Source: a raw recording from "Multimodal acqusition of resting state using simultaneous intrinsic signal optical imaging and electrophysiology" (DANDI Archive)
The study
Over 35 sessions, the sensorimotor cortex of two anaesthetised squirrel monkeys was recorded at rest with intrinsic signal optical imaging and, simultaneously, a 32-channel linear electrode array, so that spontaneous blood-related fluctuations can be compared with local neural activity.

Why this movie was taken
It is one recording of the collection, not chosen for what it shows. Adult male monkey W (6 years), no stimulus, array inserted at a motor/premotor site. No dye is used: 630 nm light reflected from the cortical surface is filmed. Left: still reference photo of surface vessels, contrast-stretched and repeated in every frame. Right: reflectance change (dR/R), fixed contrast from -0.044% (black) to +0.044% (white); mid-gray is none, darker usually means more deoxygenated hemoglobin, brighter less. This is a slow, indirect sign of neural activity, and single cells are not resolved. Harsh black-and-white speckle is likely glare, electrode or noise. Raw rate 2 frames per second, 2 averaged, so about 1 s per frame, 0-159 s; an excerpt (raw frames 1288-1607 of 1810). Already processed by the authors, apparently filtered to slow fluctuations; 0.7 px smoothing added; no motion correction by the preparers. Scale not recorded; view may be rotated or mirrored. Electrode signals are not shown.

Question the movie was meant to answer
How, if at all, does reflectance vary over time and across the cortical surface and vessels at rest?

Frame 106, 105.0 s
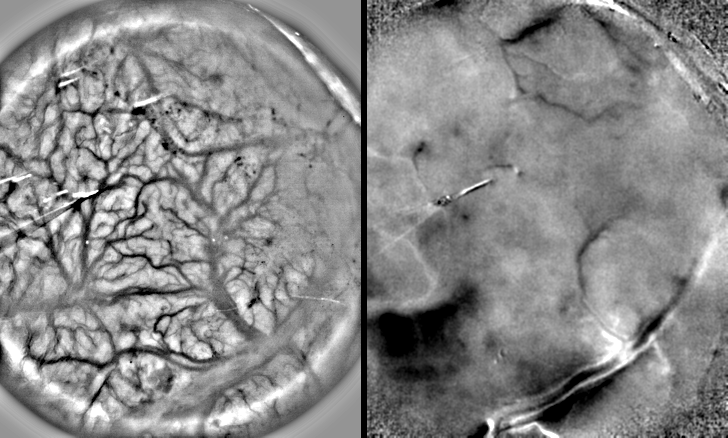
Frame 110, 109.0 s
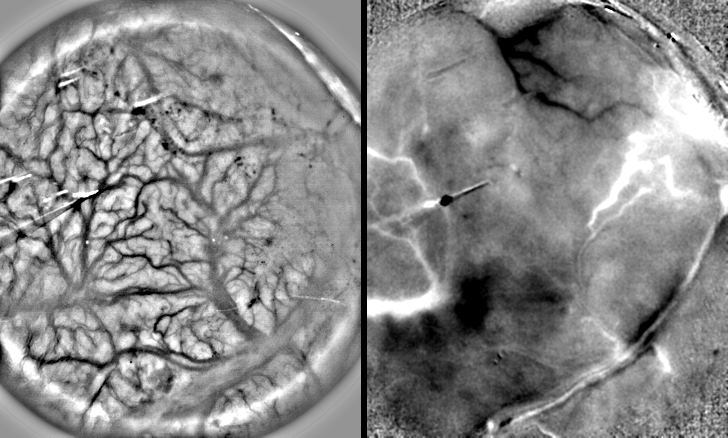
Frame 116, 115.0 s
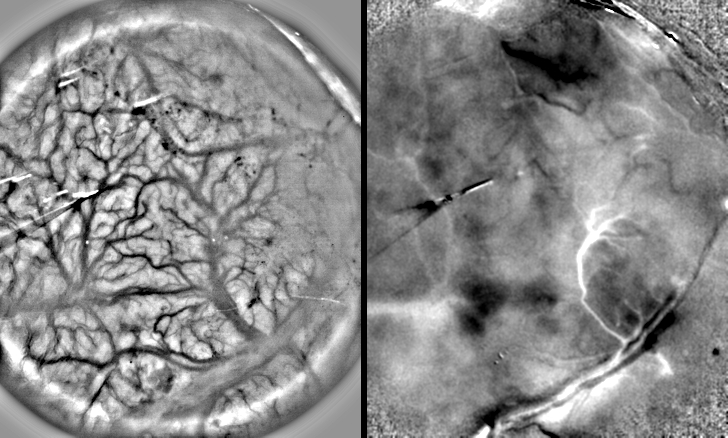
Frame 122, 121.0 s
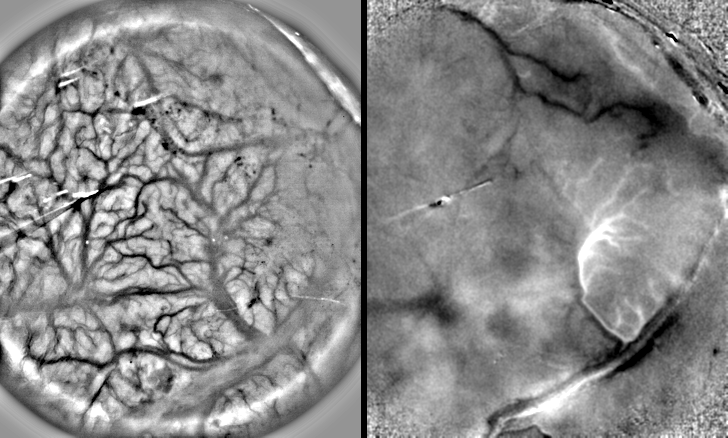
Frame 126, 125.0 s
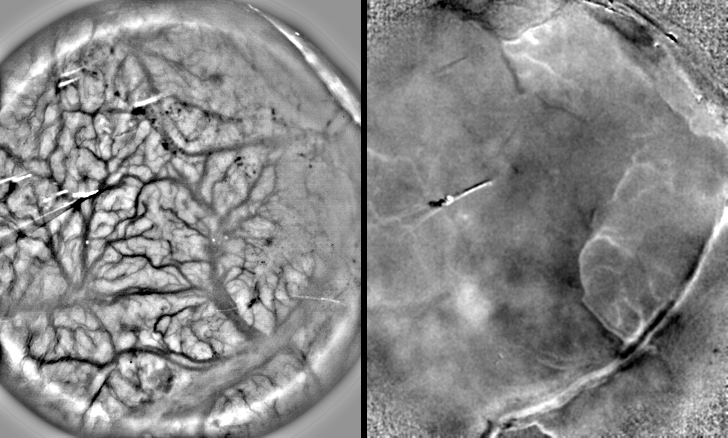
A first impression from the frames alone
The separate feeders at the bend turn bright after the outer branch, so downstream transport alone cannot explain the delay. The margin and outer branch are bright at 109 s. By 115-122 s the outer branch has faded and the fan of tributaries at the bend is strongest. The same anatomy shows a dark version of this order at 86 s (outer branch) and 91-95 s (fan), and a weaker bright version at 0-7 s. Feeders upstream of the junction should not be coloured by blood from another branch unless flow reverses. I infer that the tissue territories themselves follow one another, for example through a travelling change in arteriolar tone or supply, and that this mimics blood moving down the vein. This would change how the apparent 2-3 s lag between branch and lower course is read.

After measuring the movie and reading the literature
Delayed vein branches: one event, no rule
In one resting monkey's cortex, small side veins brightened about ten seconds after a neighbouring branch in one episode, but in only 3 of 14 turning points of that recording did they clearly follow it, so the order looks occasional rather than systematic.

First, what speaks against a rule. In this recording the fan of tributaries follows the outer branch by 3 s or more in 3 of 14 turning points, is within 2 s in 7 and leads in 4; randomised signals give as many follows (p 0.85). The full-record lag is -1 s and not significant. This meets the reader's refutation test within the 160 s excerpt; the full recording was not available.

The event at 107-123 s is nevertheless real. The outer branch half-rises at 104-105 s, the trunk's lower course at 109 s and the fan at 113-117 s. Motion explains 0.5% of the fine structure. Tips do not lag bases in two of three fan tributaries; the third is unclear. If flow runs as inferred, blood from the outer branch did not colour the fan. The fan also cannot have delayed the lower course, which half-rose earlier.

Of two other recordings of the same tree, one shows following (8 of 14, lag +4 s, p 0.04 uncorrected) and one near-synchrony (12 of 18 within 2 s, p 0.008). All three come from one animal.

The reader's travelling supply change is not supported as a steady process. Tissue slopes reverse between events, and lag does not grow with distance from the margin in any of three movies.

The likeliest account is that each branch reports its own patch of fluctuating tissue. All 15 vessel segments in three movies match nearby tissue better than distant tissue or the outer branch. But blurred light predicts this too: after subtracting nearby tissue, only 5 of 15 still correlate with it at r 0.4 or more. In the event, tissue beside the fan had peaked early, at 101 s, and outer tissue rose after its vein. Drainage is therefore an inference. The fan contributes to the trunk signal in 3 of 3 movies; the outer branch adds beyond time-shifted controls in 1 of 3.

Could the processing have made it? Authors' filtering left almost no power above 0.1 Hz, so an excerpt holds roughly ten cycles and chance sequences are easy. Averaging two frames to 1 s cannot produce lags of several seconds. Clipping flattens the upper outer branch, though not the lower. One wavelength cannot separate volume from oxygenation, and neural drive was not testable.

Nearest known work is region-specific slow oscillation on human cortex (PMC6099526), with local delay followed by venous drainage (PMC7673396) and travelling arterial vasomotion (PMC12715225). What is left is a single-junction example: branch-to-trunk lags should not be read as transit times without checking the other feeders.

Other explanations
1. Travelling change of tissue supply from the margin (the reader's), about 12%. For: order in this event; 8 of 14 in rec_16217867, where tributary lags are 3-5 s. Against: tissue slopes change sign between events (+2.3 s/100 px at 10 s, +0.1 at 115 s, -2.5 at 130 s, -3.4 at 146 s), and full-record lag falls rather than grows with distance in 3 of 3 movies (rho -0.52, -0.12, -0.25; low r at distance). Arteries not measured.
2. Chance order in narrow-band data, shared light or processing, about 16%. For: almost no power above about 0.1 Hz; surrogates give as many follows in 2 of 3 movies; vessel-minus-tissue test weak. Against: bright lines are confined to vessels, and near-synchrony exceeds chance in rec_16217870 (p 0.008; main p 0.06).
3. Downstream transport alone, about 4%. It cannot colour upstream tributaries. It may contribute: the lower course half-rises at 109 s, after the outer branch and before the fan, in this event, though the along-vein delay is a step at the junction, not a ramp.
4. Backflow, about 3%: not excluded for the third tributary.
5. Neural drive of the territories, about 5%: not testable here.

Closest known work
Nearest: PMC6099526 (opened at passages): human cortex, localised slow oxygenation oscillations, each region with its own frequency and phase differences of seconds; small vessels take part in only one. What is left as new here is only the tributary-by-tributary view at one vein junction in one monkey.
PMC7673396 (opened at passages): fMRI lags from local haemodynamic response, then carried by draining blood. Same logic; human fMRI, no individual tributaries.
PMC6756514 (opened at passages): low-frequency signal as a deoxyhaemoglobin tracer moving with blood; the transport view, in human fMRI.
PMC12715225 (opened at passages): rat optical imaging, slow vasomotion as a travelling wave along surface arteries, mean lag 0.95 s. Makes the reader's mechanism possible; arterial and near 0.1 Hz.
PMC10406257 (opening only, checks-series searches 22 and 24): time-lag mapping in awake monkeys.

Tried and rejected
Kymograph: step at the junction, no steady ramp. Vessel-minus-flank contrast: one tributary +4 s, r 0.72 to the lower outer branch (favours the reader); others 0.32 at +4 s and 0.26 at -10 s; a high-pass version was not significant. Windowed lags wandered from -10 to +2 s. Tissue lag against distance: no consistent direction. An earlier statement that fan tributaries match adjacent tissue best was too loose: one tributary matched left-side tissue (r 0.73 at +3 s) as well as fan tissue (0.72); it was rerun with tissue rings. Motion regression is negligible in this event, but 5-12% in rec_16217867. Searches on laminar venous streams and asynchronous outflow found nothing relevant.

